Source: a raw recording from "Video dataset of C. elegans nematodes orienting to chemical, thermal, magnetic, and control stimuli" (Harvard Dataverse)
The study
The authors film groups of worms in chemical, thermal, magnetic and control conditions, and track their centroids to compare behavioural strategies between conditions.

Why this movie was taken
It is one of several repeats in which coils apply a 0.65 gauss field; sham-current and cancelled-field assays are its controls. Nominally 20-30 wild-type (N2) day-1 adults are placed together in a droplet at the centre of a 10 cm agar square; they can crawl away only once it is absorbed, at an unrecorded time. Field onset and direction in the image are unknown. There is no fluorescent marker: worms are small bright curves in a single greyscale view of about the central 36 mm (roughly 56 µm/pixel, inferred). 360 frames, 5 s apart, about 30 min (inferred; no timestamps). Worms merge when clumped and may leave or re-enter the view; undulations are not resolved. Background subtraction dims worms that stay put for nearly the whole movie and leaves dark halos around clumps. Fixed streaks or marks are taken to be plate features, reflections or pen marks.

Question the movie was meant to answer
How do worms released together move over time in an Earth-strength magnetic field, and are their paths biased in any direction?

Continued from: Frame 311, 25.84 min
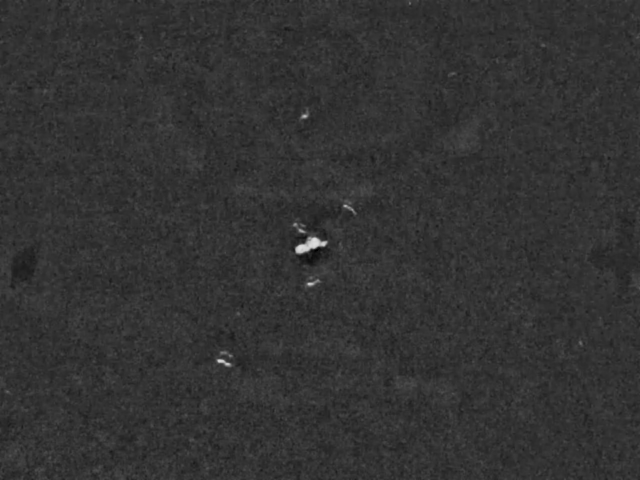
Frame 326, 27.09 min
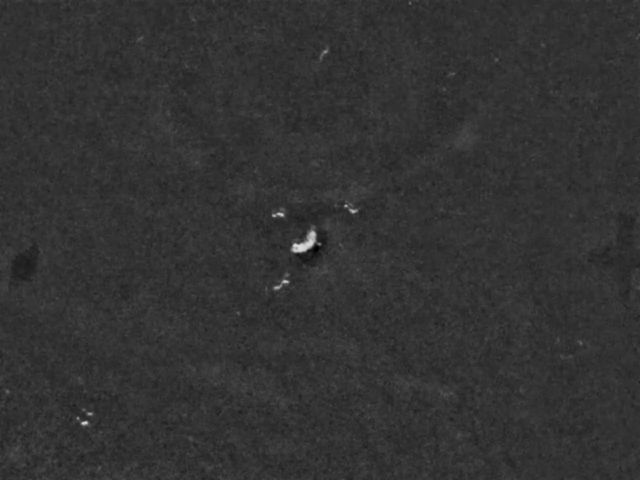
Dispersal and local search now run side by side: one worm really leaves while others turn back close to the clump. The worm about 8 mm out travels to roughly 16 mm, never turning back toward the clump. It crawls at about 0.15 mm/s for 40 s, slows to near 0.1 mm/s as its path bends, then speeds up again, so it probably steers by curving rather than by reversing.

On the other side, a second worm advances in bouts from about 7 to 11 mm, then nearly stops for the last 25 s, as in a pause or reorientation.

The worm that had returned to about 2 mm does not rejoin: it drifts out to 3.7 mm, then doubles back. The body just outside the clump gets free, crosses to within about 1.4 mm of the lone neighbour, then retraces its course, which fits a reversal or sharp turn. The neighbour slowly changes its bend around then but stays put. The clump extends an arm and folds it in.

The two outward worms' net courses differ by about 130°, giving no sign of a shared magnetic heading.

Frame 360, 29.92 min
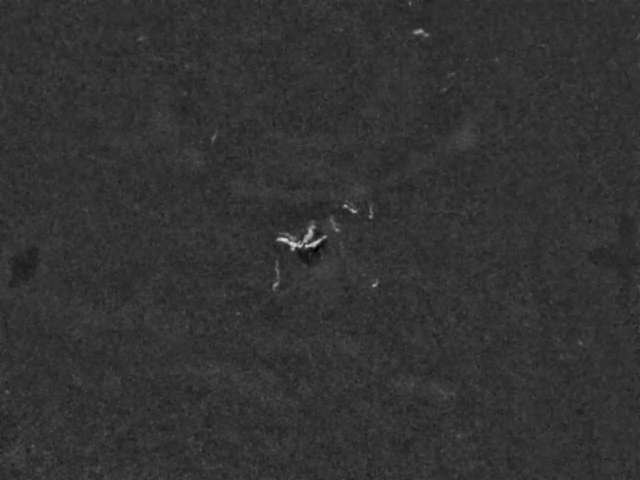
The clump opens up near the end of the film, as worms come free on several sides and travel in different search phases. It is compact at 28.50 min, then spreads into radiating bodies and arms almost 3 mm across by 29.92 min. About five worms now lie apart within 6 mm, including the lone neighbour, which still goes nowhere. Weakening film or renewed crawling could explain this; as earlier loosenings reversed, it may not last.

Two free worms meet about 3 mm from the clump at 27.42 min and travel together, touching or nearly so, until about 28.7 min. They then part: one runs from about 5.5 to 7.5 mm out at a steady 0.1 mm/s, while the other circles back past the clump. Worms can thus stay together on open agar well away from the release spot, so contact or surface tension between bodies may contribute to clumping. A third, on the opposite flank, reaches nearly 6 mm, then turns back to about 4 mm. The worm at 16 mm leaves the view, probably reappears near the edge and is lost again. The one that had paused at 11 mm leaves too, and probably returns by 29.33 min.

Nearly half an hour of reversals, arcs and re-entries shows no common heading. Without field direction or complete tracks, a weak magnetic bias cannot be excluded.

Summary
Crawling *C. elegans* explore by alternating forward runs with reversals, turns and gradual curves, so each worm's spread depends on how often it reorients. At 0.00 min about eight worms were free and many were probably still clumped. Early runners covered ground at 0.1–0.3 mm/s, and two left the view by 2.75 and 3.00 min. Another stalled near 14.5 mm at 4.08 min, came back to about 5 mm by 6.67 min, crawled past the clump and probably joined it at about 9.1 min. From about 8 to 22 min, worms left the clump, turned and merged with it again, usually within a minute or two (14.33, 16.7, 17.33 min), while it repeatedly tightened and loosened. One crawled about 27 mm between 18.83 and 21.67 min yet ended only 4.3 mm away. Longer runs resumed after 23.00 min: one worm reached 11 mm and turned back, and another reached 16 mm by 27.09 min. At 29.92 min the clump had opened into radiating bodies, with several worms free nearby. Local search explains much of this movement; moisture, contact or chemical cues may have kept worms near.

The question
The movie answers the first part partly: worms released together dispersed slowly and incompletely, mixing runs, turn-backs and returns. It gives no lasting directional bias. All sightings beyond 6 mm in the first 7.5 min lay in one half of the view, but they came from a few worms with an early head start. After that, most (47 of 73, sampled every 10 s) lay in the opposite half. Other repeats do not rescue a bias: three further field movies shared no image direction, and the single sham-current and cancelled-field movies examined were just as lopsided. Field direction is unknown and worms re-enter, so a weak effect cannot be dismissed. In other work, worms hold courses for tens of minutes without any imposed cue (PMC3818405), and a blinded test at the same strength found no orientation (PMC5898909).

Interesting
1. The clump persisted for half an hour while exchanging worms with the agar. Several departures and merges can be followed without a gap, so capillary film alone does not explain it; chemical cues, moisture, contact or frequent turning might. The field is not needed: the sham movie kept its clump to the end, one cancelled-field clump emptied by about 14 min, and field repeats broke up anywhere from about 5 to after 27 min. A worm-free wet spot and chemosensory mutants would separate the explanations.

2. One neighbour, about 2.5 mm from the clump, never travelled. It flexed visibly until about 8 min, then held nearly one posture for minutes at a time, with slow shifts at about 12.5, 18.1, 21.8, 23 and 26.7 min. It looks alive but injured, stuck or quiescent. A second worm touched it at about 0.5 min and cannot be followed afterwards, so I am not certain it is a single animal. High-magnification filming, then moving it to fresh agar, would tell.

3. Streaks across the agar strengthened until about 2 min and faded by about 3.6 min, so they are not fixed marks. They could be drying surface moisture or a passing reflection. They may have hidden worms early, but far worms stayed on one side for minutes after they faded. Filming a worm-free plate would show what they are.

